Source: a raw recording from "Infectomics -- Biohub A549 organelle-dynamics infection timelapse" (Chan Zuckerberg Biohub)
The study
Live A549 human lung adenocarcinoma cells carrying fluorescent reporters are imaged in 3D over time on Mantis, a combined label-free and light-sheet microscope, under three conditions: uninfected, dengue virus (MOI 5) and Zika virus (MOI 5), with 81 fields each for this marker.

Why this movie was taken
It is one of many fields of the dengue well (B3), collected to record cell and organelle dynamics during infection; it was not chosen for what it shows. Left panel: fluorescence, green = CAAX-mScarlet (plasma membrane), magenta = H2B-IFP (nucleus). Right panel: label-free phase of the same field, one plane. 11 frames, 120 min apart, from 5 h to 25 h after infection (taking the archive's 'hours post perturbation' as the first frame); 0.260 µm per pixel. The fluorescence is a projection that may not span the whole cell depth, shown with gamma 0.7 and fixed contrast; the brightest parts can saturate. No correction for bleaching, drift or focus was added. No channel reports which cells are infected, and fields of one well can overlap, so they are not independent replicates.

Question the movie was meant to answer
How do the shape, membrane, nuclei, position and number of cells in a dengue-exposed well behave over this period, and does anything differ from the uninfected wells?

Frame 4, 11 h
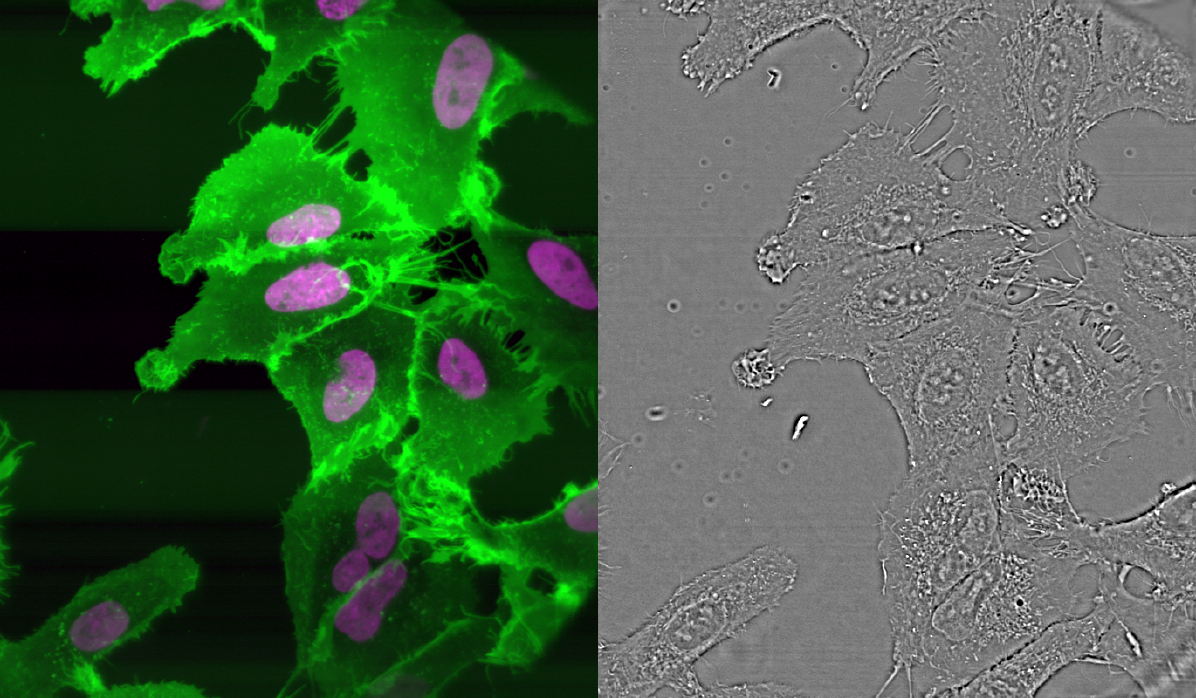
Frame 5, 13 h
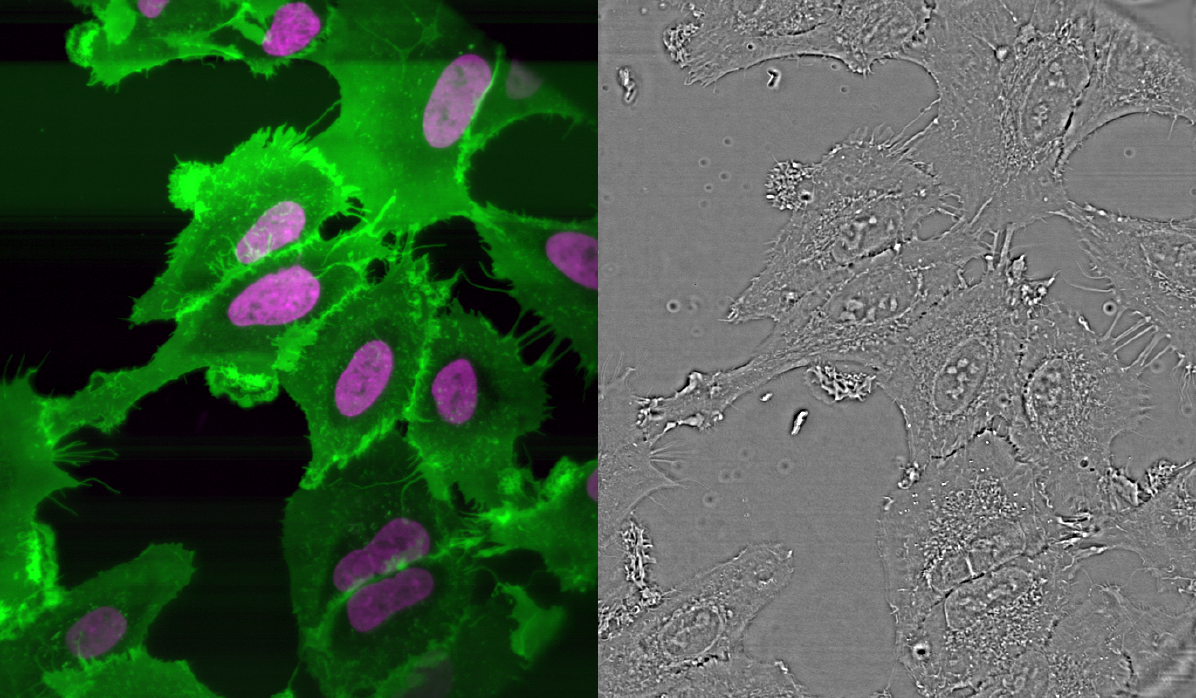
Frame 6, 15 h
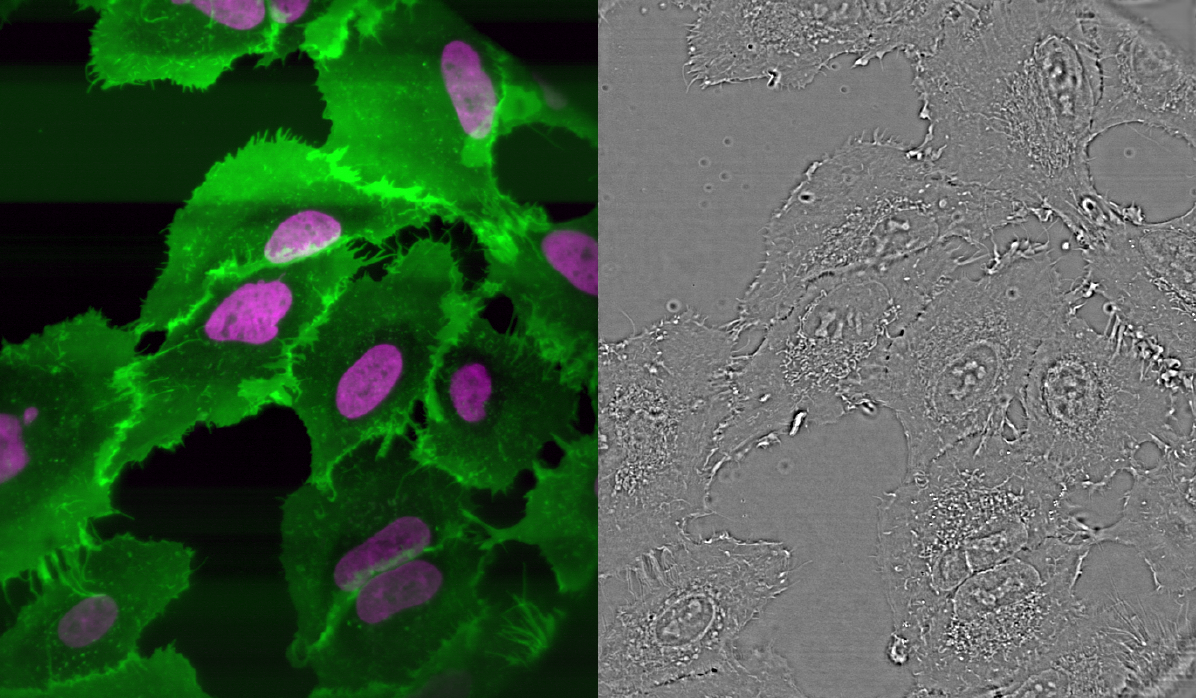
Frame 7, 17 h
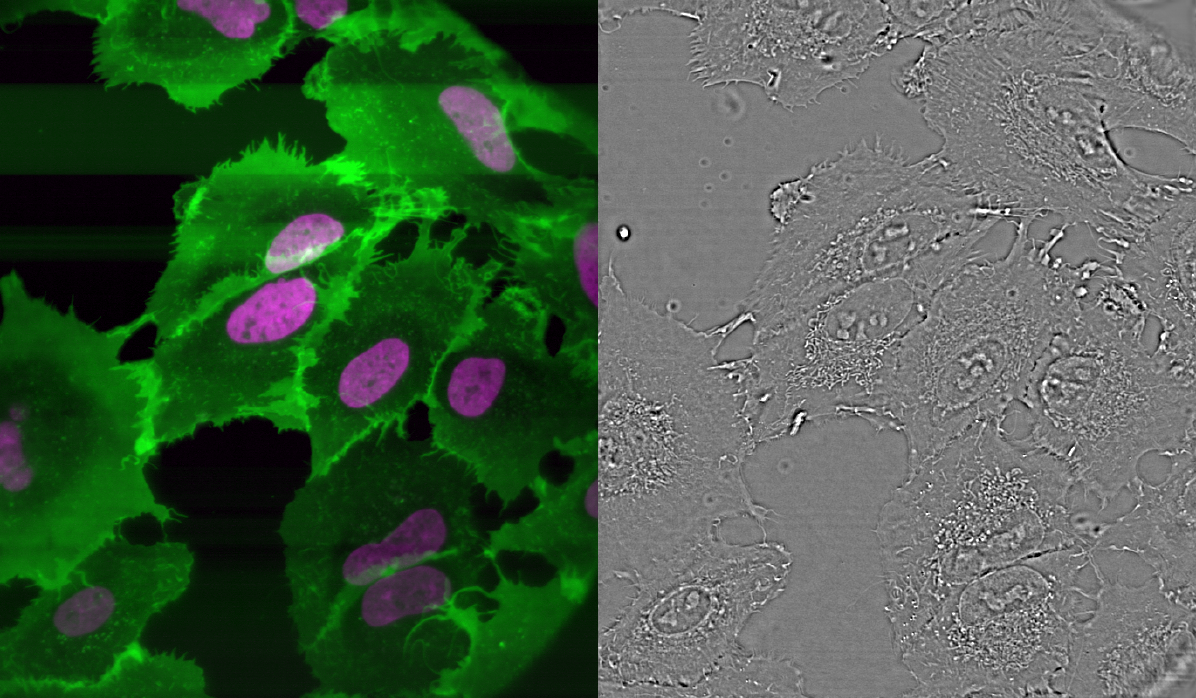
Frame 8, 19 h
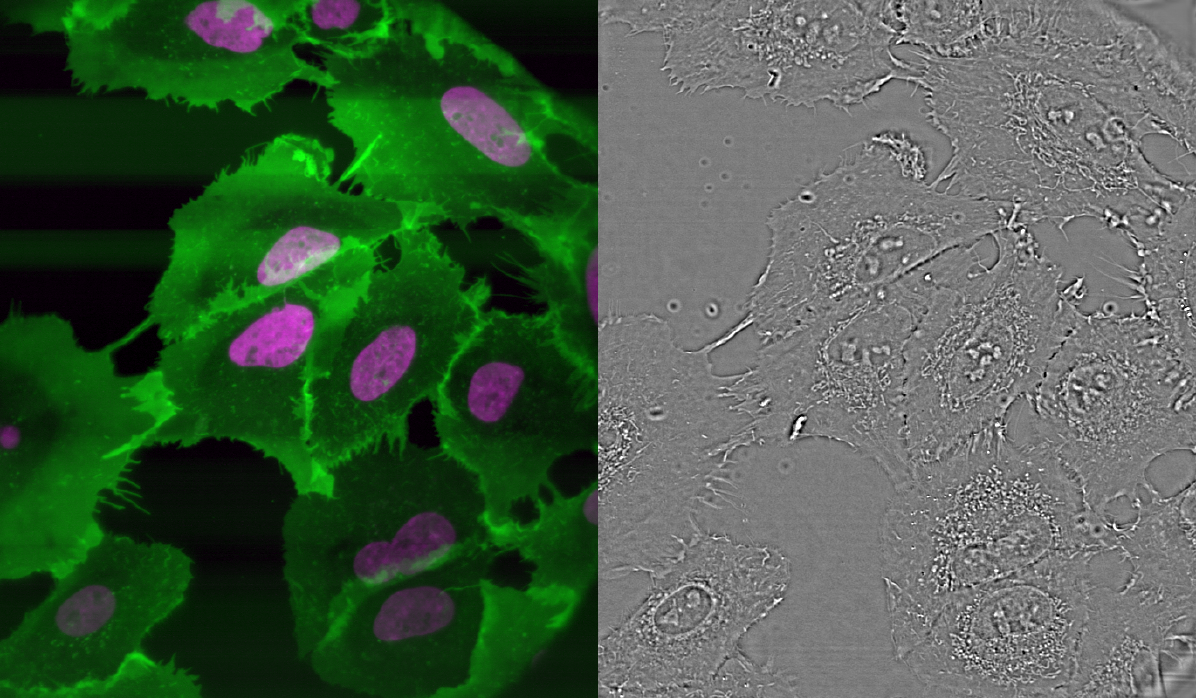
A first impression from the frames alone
Sister nuclei stay linked by an H2B thread for at least 14 h while it lengthens several-fold. Seen: an H2B strand joins the sisters at 11 h. It is reduced to a stub at 15-17 h, is plain again at 19 h, lengthens through 21-23 h, and is faint and bowed at 25 h. No matching CAAX line follows it. Inference: this is a chromatin bridge from incomplete segregation that slackens and re-extends as the cells move. The daughters crawl, ruffle and change partners while tethered, so the bridge does not stop migration. It is bowed rather than taut at its longest, so chromatin may be being drawn out of a nucleus rather than stretched elastically. It is not evidence of dengue, because an uninfected field also has a long-lasting strand.

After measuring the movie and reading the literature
Sister nuclei joined by a lengthening chromatin bridge
After one cell divided, a thin thread of chromatin joined its two new nuclei in six of eight frames between 11 and 25 h, ending nearly four times longer; it is a known kind of division error, and an uninfected well shows it too.

The test that the headline claim most needs came out against it or could not be run. The first reader said two sister nuclei stay linked for at least 14 h. The thread is seen joining both in 6 of 8 frames. At 15 h only a stub remains; at 17 h two stubs face each other, and a synthetic line of 19 h brightness placed in that short gap is recovered while the real gap is at background. Tracing it in depth is impossible: only projections are available.

What is seen is one pair. The mother has one nucleus at 7 h and two sisters at 9 h, with only haze between them. From 11 h a narrow H2B line joins them across the membrane seam. Its mean intensity is 0.12-0.50 of nuclear mean, against 0.01-0.02 for paths between unlinked nuclei. It measures 5.5 µm at 11 h, 7.2 at 13, 5.8 at 19, 10.0 at 21, 17.1 at 23 and 21.5 at 25 h, where part is near noise. Membrane signal shows little or no excess along it at 19-25 h.

The best reading is a chromatin bridge from incomplete segregation (about 90%). That it is one thread throughout is inferred (about 80%): the 19 h line lies where the stubs faced each other, and an uninfected bridge also looks broken at 13 h and whole at 15 h. The rival, a break and a later strand, keeps about 10%.

Projection could have produced the gaps, the dimming at 25 h and, less likely, an apparent join between structures at different depths. It is unlikely to have made a line that follows both nuclei from 19 to 25 h. Two-hour sampling hides its origin.

Whether chromatin is drawn out or stretched cannot be told. Length tripled from 19 to 23 h without a fall in intensity. Then intensity fell by more than half with 26% more length. Bowing is slight (length/chord 1.04-1.06), so the contrast with a taut thread is weak.

Of five other movies, one uninfected field has a clear bridge up to 36 µm, one dengue field a faint link, and three none. By eye, roughly 2 of 12 recently divided pairs had a long-lived bridge, too few and unblinded for a rate. Dengue is not implicated; which cells are infected is unknown.

No paper accompanies the data. PMC7347108 already reports interphase bridges lasting about 10 h, lengthening with cell movement, slack in places and losing histones when stretched. Only the cell line and this example are left as new.

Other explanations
1. Broke by 15-17 h and a different strand formed or rejoined by 19 h: about 10%. For: stubs, and the negative 17 h gap test. Against: stub and line positions agree; a similar gap closes in the control.
2. Protrusion from one nucleus overlying the other in projection: about 5%. For: no z data. Against: the line has a base at both nuclei and follows both at 19-25 h.
3. CAAX bleed-through or a membrane fibre: about 1%. Against: little or no CAAX excess along the line at 19-25 h; bright CAAX fibres nearby give no comparable H2B line. At 11-13 h the line crosses bright CAAX, so that test is weaker there.
4. Drawn out of a nucleus or stretched: cannot tell. 19 to 23 h: length x3 with no fall in line intensity (median 0.13, 0.29, 0.34; same order at four distance cut-offs) favours feeding out. 23 to 25 h: median falls to 0.12 with only 26% more length, which fits thinning, histone loss or leaving the projected depth. 11-13 h was brighter (0.40-0.55) than 19 h, so intensity is not a steady measure of chromatin amount.
5. Caused by infection: not supported; an uninfected field has a longer, brighter bridge.

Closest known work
Nearest, opened: PMC7347108 (Umbreit et al. 2020; passages read). Bulky chromosome bridges persist many hours into interphase (median about 10 h), extend to hundreds of µm as cells migrate, show taut and slack segments, lose nucleosomes when stretched, and rarely break before the next mitosis in less motile lines or on short patterns (<50 µm). Same: persistence, elongation with cell movement, slack. Differs: those bridges were induced and seen with GFP-BAF, which is not lost on stretching; here one arises without a stated inducer, in A549, seen with H2B. What is left as new: only another cell line and one example.
PMC12528419 (passages read): stretched and loose bridges deform nuclei; live imaging up to 120 min.
PMC8505897 (passages read): some bridges stay unbroken into interphase; visible gaps at mitosis are often real breaks, which bears on the 15-17 h gap.
PMC2851613 (passages read): HeLa H2B-GFP time-lapse of bridges and micronuclei under hydroxyurea.
Maciejowski et al. 2015 is cited in these but was not retrieved.

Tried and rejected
Continuity at 15-17 h: the gap test with an injected line came out against an in-plane thread at 17 h and was uninformative at 15 h. Automatic tracing at 17 h ran to the nearest nuclear edges and was not used.
Parallel-offset H2B nulls at 21-25 h were contaminated by nuclei; paths between unlinked nuclei were used instead.
A chromatin mass balance was abandoned because the projection may not span the cell.
Not possible here: z-stack tracing, lamin/BAF/RPA/midbody staining, blind counts over all 243 fields, identifying infected cells.
B3_004002 was not counted as a firm repeat: faint (median 0.05-0.12), beaded, origin between frames.
A search for a dengue link to bridges returned none.

